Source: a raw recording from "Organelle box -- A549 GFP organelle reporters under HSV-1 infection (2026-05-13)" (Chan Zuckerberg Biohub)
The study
Live A549 human lung adenocarcinoma cells, each well carrying one of eight GFP-tagged organelle markers, are left uninfected or given mCherry-tagged herpes simplex virus 1 (HSV-1) at MOI 3 and imaged on a spinning-disk confocal every 3 h.

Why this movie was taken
It is one field of many in a systematic collection, not chosen for what it shows. Well C2 received virus (16 fields with this marker); well D2 is the uninfected control (8 fields). Top left: GFP-MAP4, a microtubule marker, as the archive's maximum projection, which may not span the whole cell depth. Top right: label-free phase reconstructed from brightfield, one plane. Bottom left: viral mCherry, which fills infected cells, one plane. Bottom right: Hoechst (DNA), one plane. There are 8 frames, at 0, 3, 6, 9, 12, 15, 18 and 21 h after virus was added; 0.352 µm per pixel. Fluorescence is reduced in size and shown at gamma 0.7 with fixed contrast, and the brightest parts can saturate. Bleaching, drift and focus are uncorrected. Cells can move, divide or detach unseen between frames, and fields of one well may overlap and are not independent replicates.

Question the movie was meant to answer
Do the microtubule marker, cell shape, nuclear DNA stain and viral mCherry signal change over 21 h after virus is added, and if so, when and in which cells?

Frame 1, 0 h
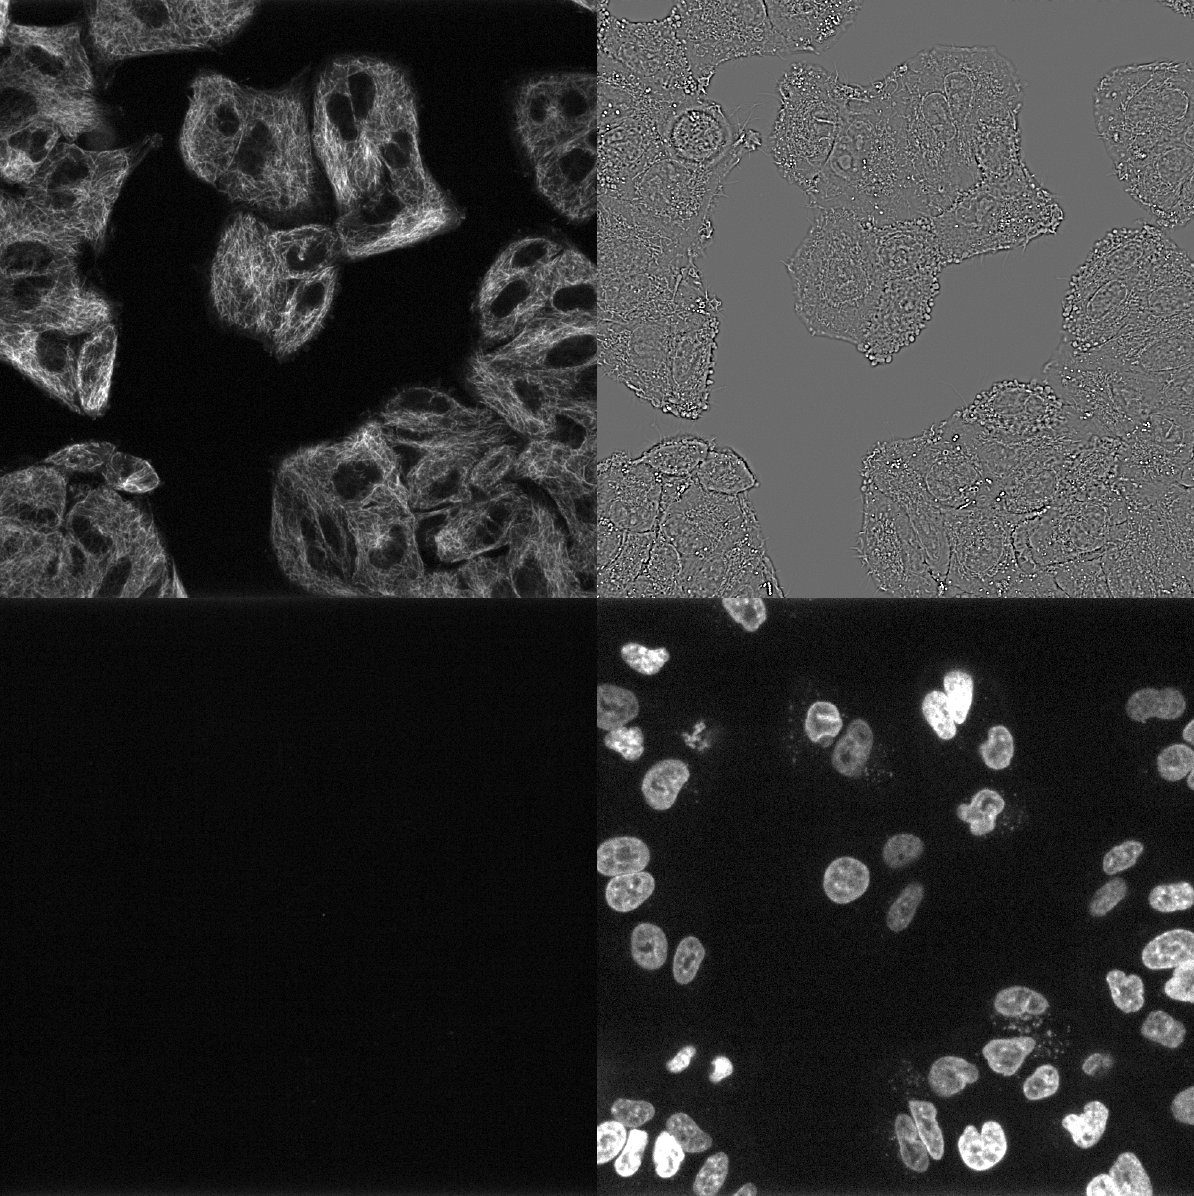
These A549 lung epithelial cells grow in flat, cohesive islands, each supported by a microtubule network that organises transport, holds organelles in place and builds the spindle at division. GFP-MAP4 binds along the microtubule lattice, so it reports polymer arrangement. HSV-1 depends on these tracks: in other work, incoming capsids ride dynein toward the nucleus and release their DNA through nuclear pores, and later infection remodels both microtubules and chromatin. The experiment asks when individual cells begin expressing viral mCherry, and whether their microtubules, shape and DNA change with it.

At 0 h the cells look like a healthy, growing culture. Fine MAP4-decorated filaments fill the spread cytoplasm, often bundled along cell edges, and leave the nuclei as dark ovals. Hoechst shows textured interphase chromatin in oval or lobed nuclei, with no general clearing or margination. One rounded cell in the upper-left island has irregular condensed chromosomes, so it is in mitosis, probably prometaphase. Two small adjoining cells in the lower-left island have compact, bright nuclei and are probably newly divided daughters. Viral mCherry is essentially absent, as expected before viral genes have been expressed; this cannot show which cells have already bound or taken up virus.

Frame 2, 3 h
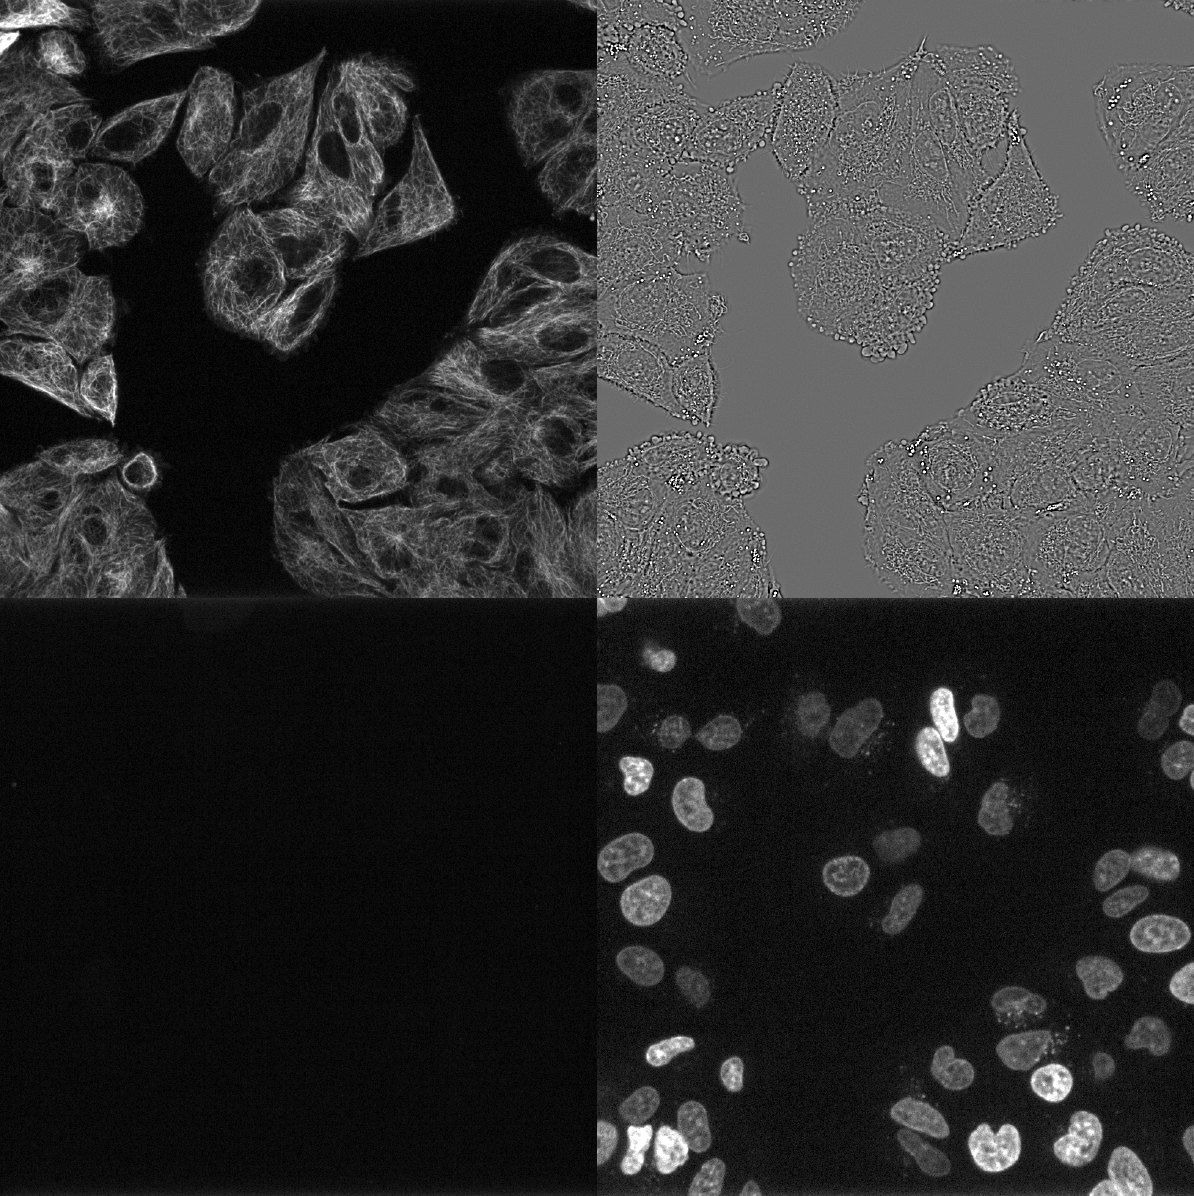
The virus has had time to enter cells, but it has barely begun to show itself. Viral mCherry remains near background, with at most a very faint haze in one cell at the top edge that needs the next frame to confirm. Early HSV-1 expression can precede visible reporter, so dark cells may already be infected.

The mitotic cell has apparently completed division: two similar, dim interphase nuclei now lie side by side where its chromosomes were. Microtubules have rearranged elsewhere. Several left-island cells now gather MAP4 filaments into a central aster, probably at the centrosome, while a lower-right cell keeps the aster it already had at 0 h; central-island cells have become narrower and more angular. Uninfected cells can show asters too, so they are not a sign of infection by themselves. One of the small lower-left cells has contracted to a MAP4 ring with a blebbed border.

Hoechst has dimmed to about half in a typical nucleus, and one round central nucleus shows a sharper rim. Nuclei in uninfected wells change much less over the same hours, so early infection could contribute, but dye loss, focus or a difference between wells could too.

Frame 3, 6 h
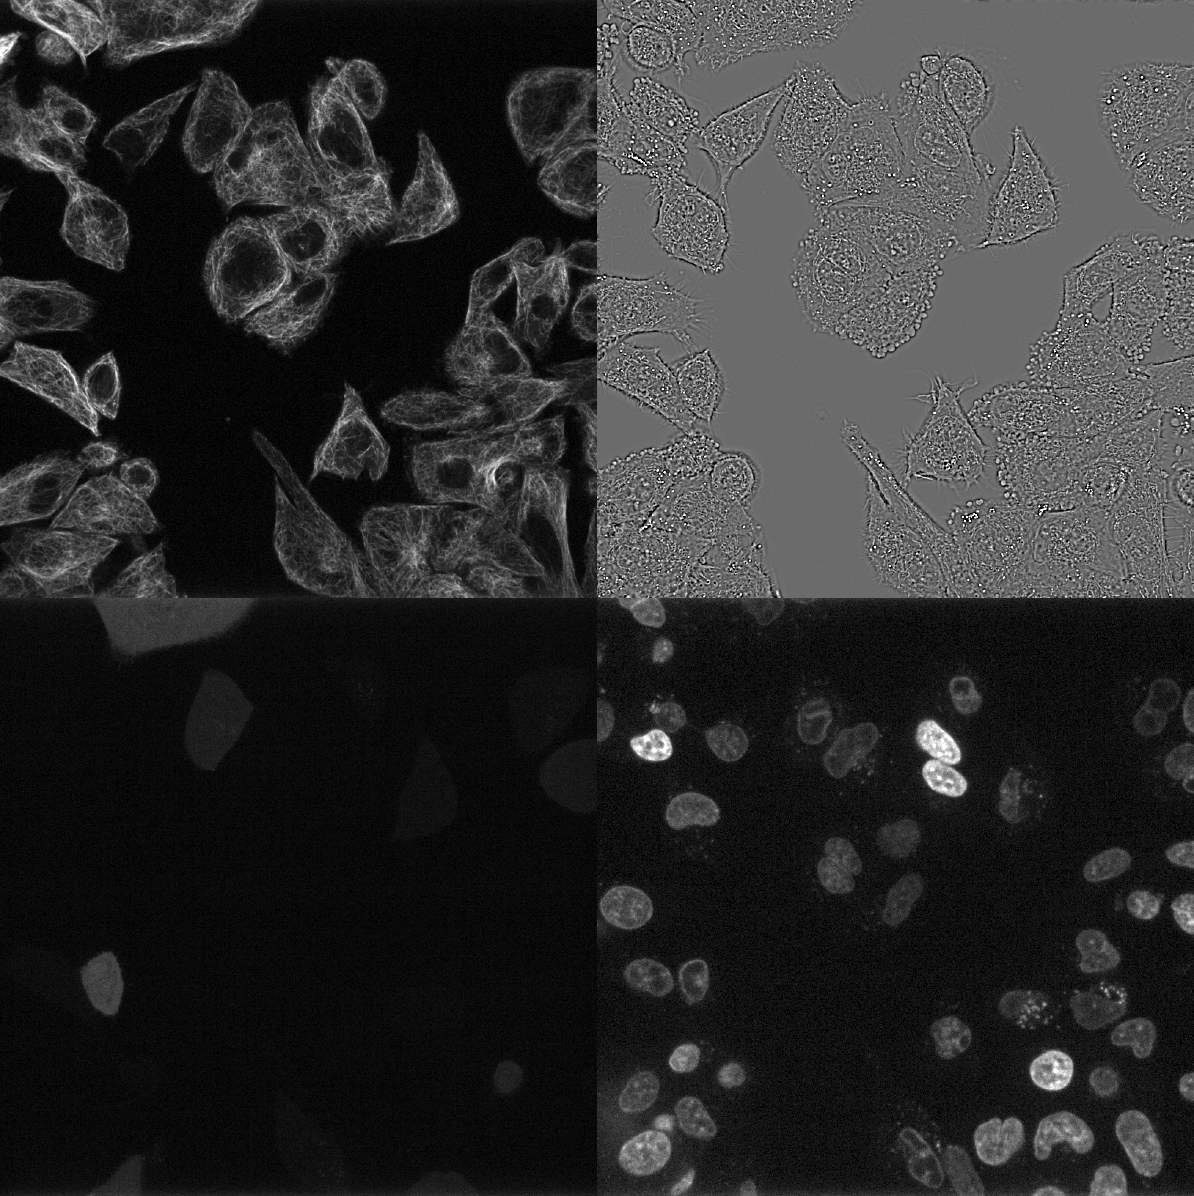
Viral gene expression has now become visible, but unevenly. The top-edge cell confirms the faint 3 h haze and is clearly mCherry-positive, as is a small cell at the left island's lower tip. The left one of two adjoining upper-central cells, a rounded cell in the lower-right island and several others are weaker. This spread probably reflects differences in virus dose and in how quickly each cell starts expression.

In the left-tip cell, Hoechst now outlines the nuclear rim around a paler interior, which fits viral replication compartments pushing host chromatin outward, though they are not labelled. The positive upper-central nucleus also has a bright edge with a strand across it, but a similar strand crossed it at 0 h, so this is probably an old fold in the nucleus rather than a viral effect. The neighbouring bright nuclear pair keeps its textured chromatin and lacks mCherry. The round central nucleus flagged at 3 h now looks lobed in an mCherry-dark cell, weakening that sign.

Cells are also retracting and the islands opening, with MAP4 bundles along narrowed edges and around nuclei, and the left-island asters gone. Many retracting cells are mCherry-dark. In uninfected wells cells spread over the same hours instead, so ordinary motility is a poor explanation; infection that has not yet lit the reporter is more likely.

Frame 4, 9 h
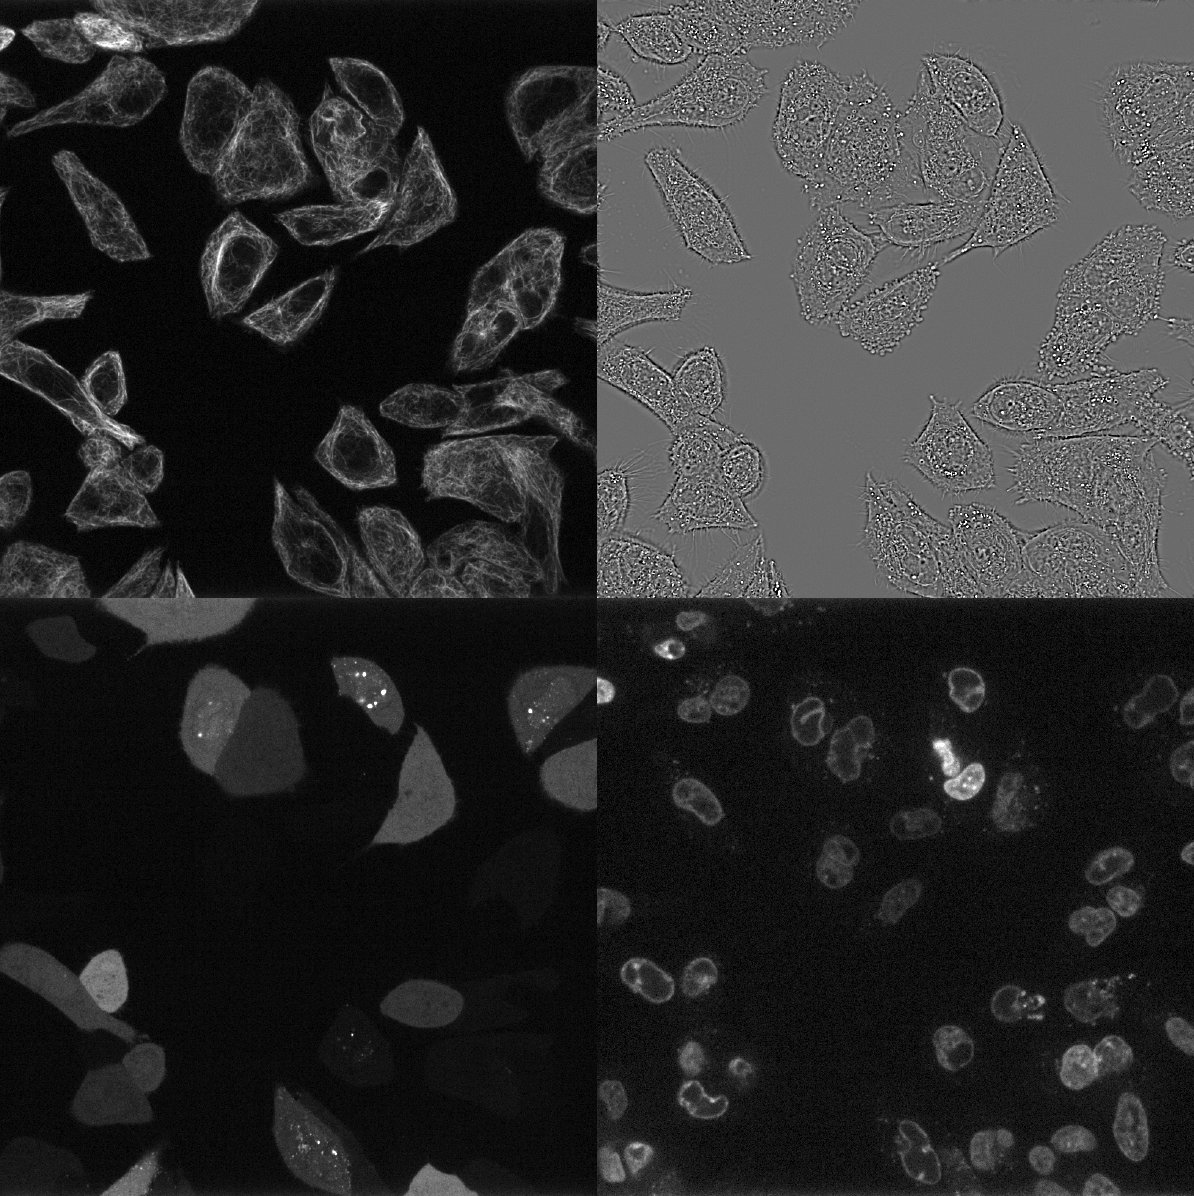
Viral gene expression is now spreading and intensifying across the population. Cells that were faint at 6 h are clearly mCherry-positive, and several lower-left and right-hand cells have joined them, while other cells remain dark. Some positive cells add bright mCherry puncta over or near the nucleus, possibly sites where viral protein concentrates. Others stay diffuse, so the cells probably differ in stage.

Chromatin reorganisation follows in several positive cells: Hoechst traces rims or crescents around paler interiors, strengthening the replication-compartment interpretation. A milder rim has also begun in the elongated left cell, which is mCherry-dark. The mCherry-dark bright pair does something different: one nucleus has become compact and irregular, perhaps from cell stress or compression, while its sister remains textured.

The islands have opened further. MAP4 still marks filamentous microtubules even in strongly positive cells, often bundled at edges or curved around nuclei, so this is rearrangement rather than wholesale loss. Dark cells reshape too; since uninfected cells go on closing their gaps at this age, the dark ones may be infected cells whose reporter is still below view. The small rounded positive cell in the lower-right island is no longer identifiable; its fate is unknown.

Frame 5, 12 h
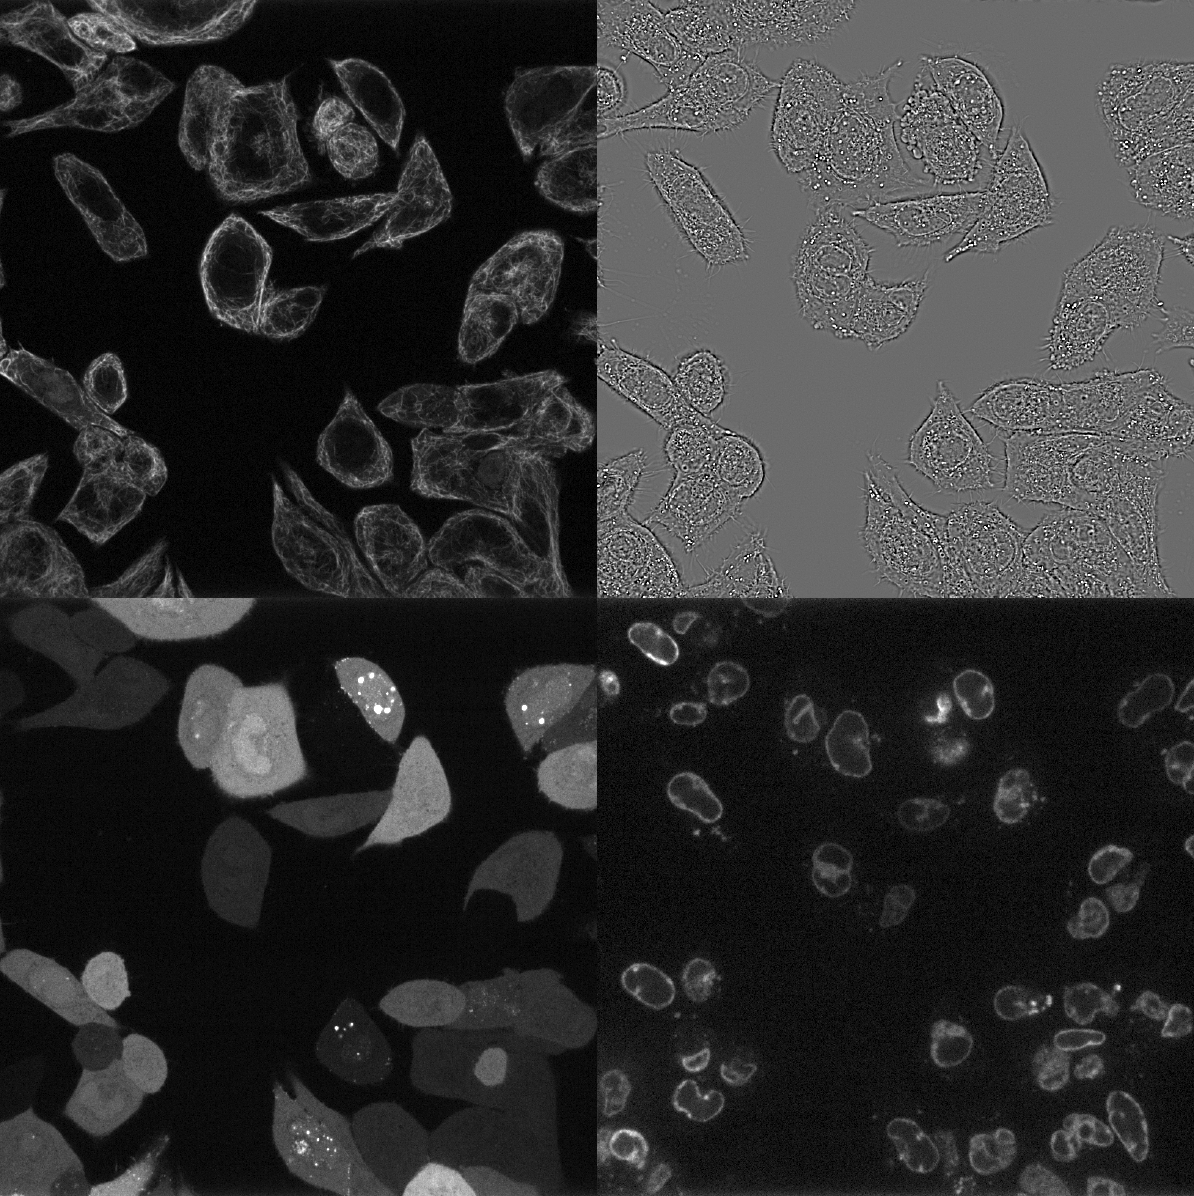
Viral expression has now taken hold in most of the field: cells that were faint at 9 h are bright, and several dark ones have become mCherry-positive. The broad upper-central cell rose steeply, with mCherry now filling a lobed region inside its nucleus, which fits viral protein gathering in replication compartments. In the upper crescent-shaped cell, puncta have enlarged, perhaps by merging. In the lower-right island a small, round, mCherry-bright body with its own small nucleus sits within the outline of a much dimmer cell, close to where the rounded positive cell was at 6 h; it may be that cell, either overlapping or engulfed.

Hoechst rims around paler interiors are now common. The elongated left cell's rim has sharpened, to more than twice the brightness of its interior, while the cell is still mCherry-dark, so chromatin change may precede visible reporter there.

Microtubules persist but are shifting outward: the upper-central cell and several others keep MAP4 bundles along their edges, with sparser filaments centrally.

The bright nuclear pair now belongs to two cells that have rounded up against each other, about 12 and 17 µm across, with blebbed borders in phase and MAP4 filaments still filling both. One nucleus is a compact hook and the other a blurred patch, partly because rounding moves it out of the imaged plane. With almost no mCherry yet, this is stress or early damage rather than established death, and its link to infection is uncertain.

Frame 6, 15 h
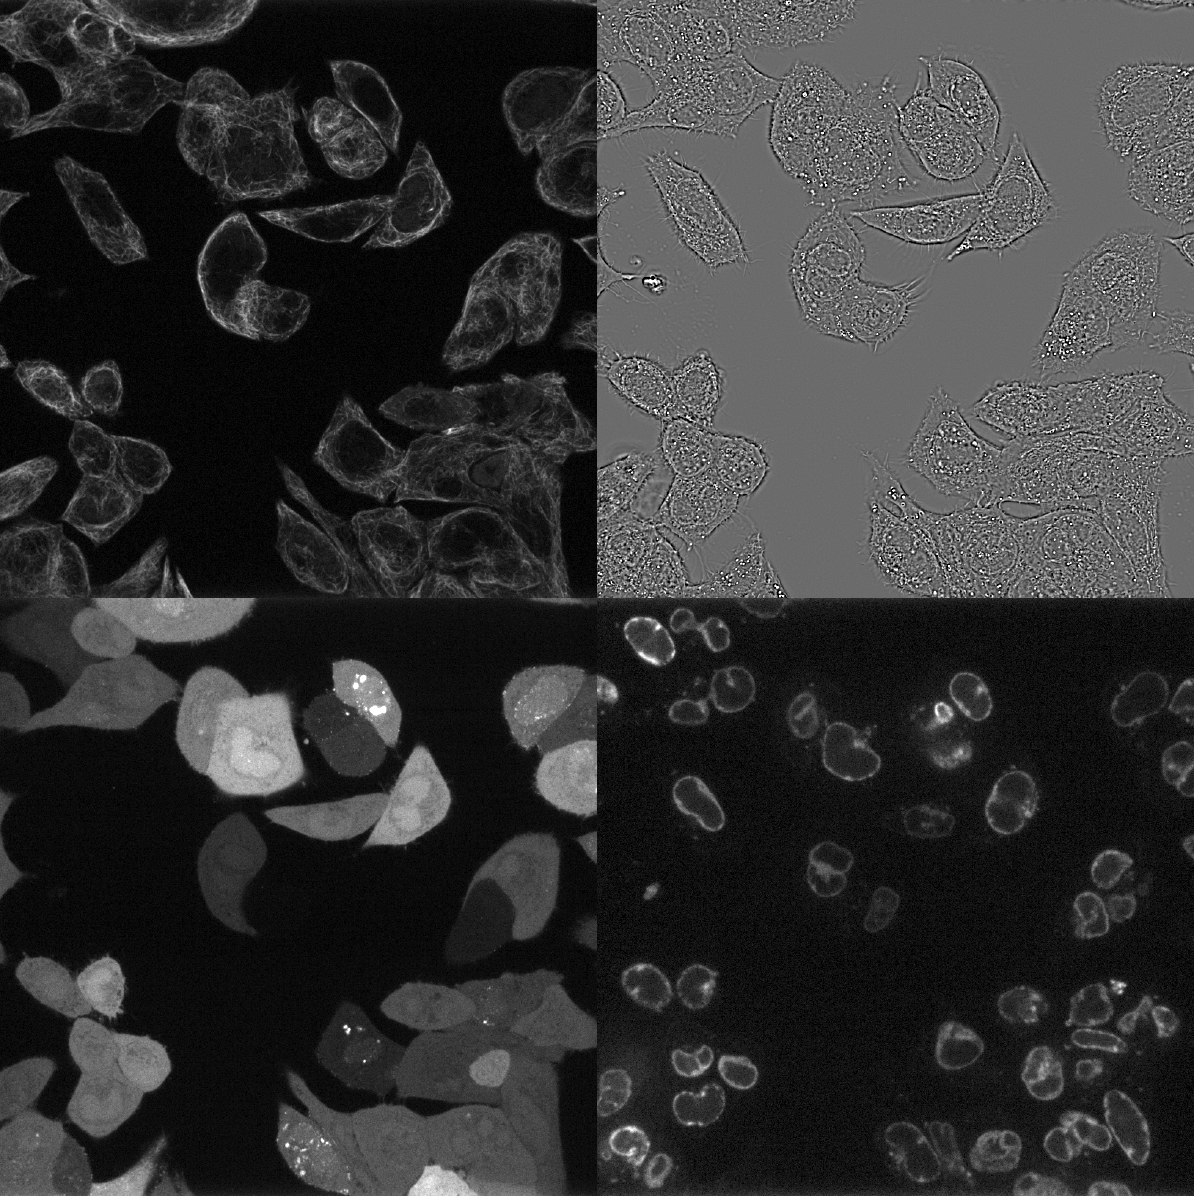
Viral expression is still deepening and recruiting late cells. The tailed cell right of centre makes the clearest transition: diffuse mCherry has given way to two nuclear lobes while its textured chromatin has become a rim with a band between them. That coupling supports growing replication compartments displacing host DNA. The dark round lower-left cell is now as bright as its neighbours, and the lower partner of the right-hand pair is faintly positive.

The two rounded cells beside the crescent-shaped cell have settled into a smooth joint outline and both now express dim mCherry. MAP4 filaments fill each of them, so they are still making protein and holding their microtubules, although their chromatin remains irregular. Infection may have driven the rounding, before the reporter showed.

Microtubules remain filamentous but reorganise differently: the upper-central cell's edge bundles have loosened into an irregular mesh, while one elongated lower-left cell has contracted to an oval. The elongated left cell keeps its chromatin rim but remains mCherry-dark, so a rim is not always matched by visible reporter.

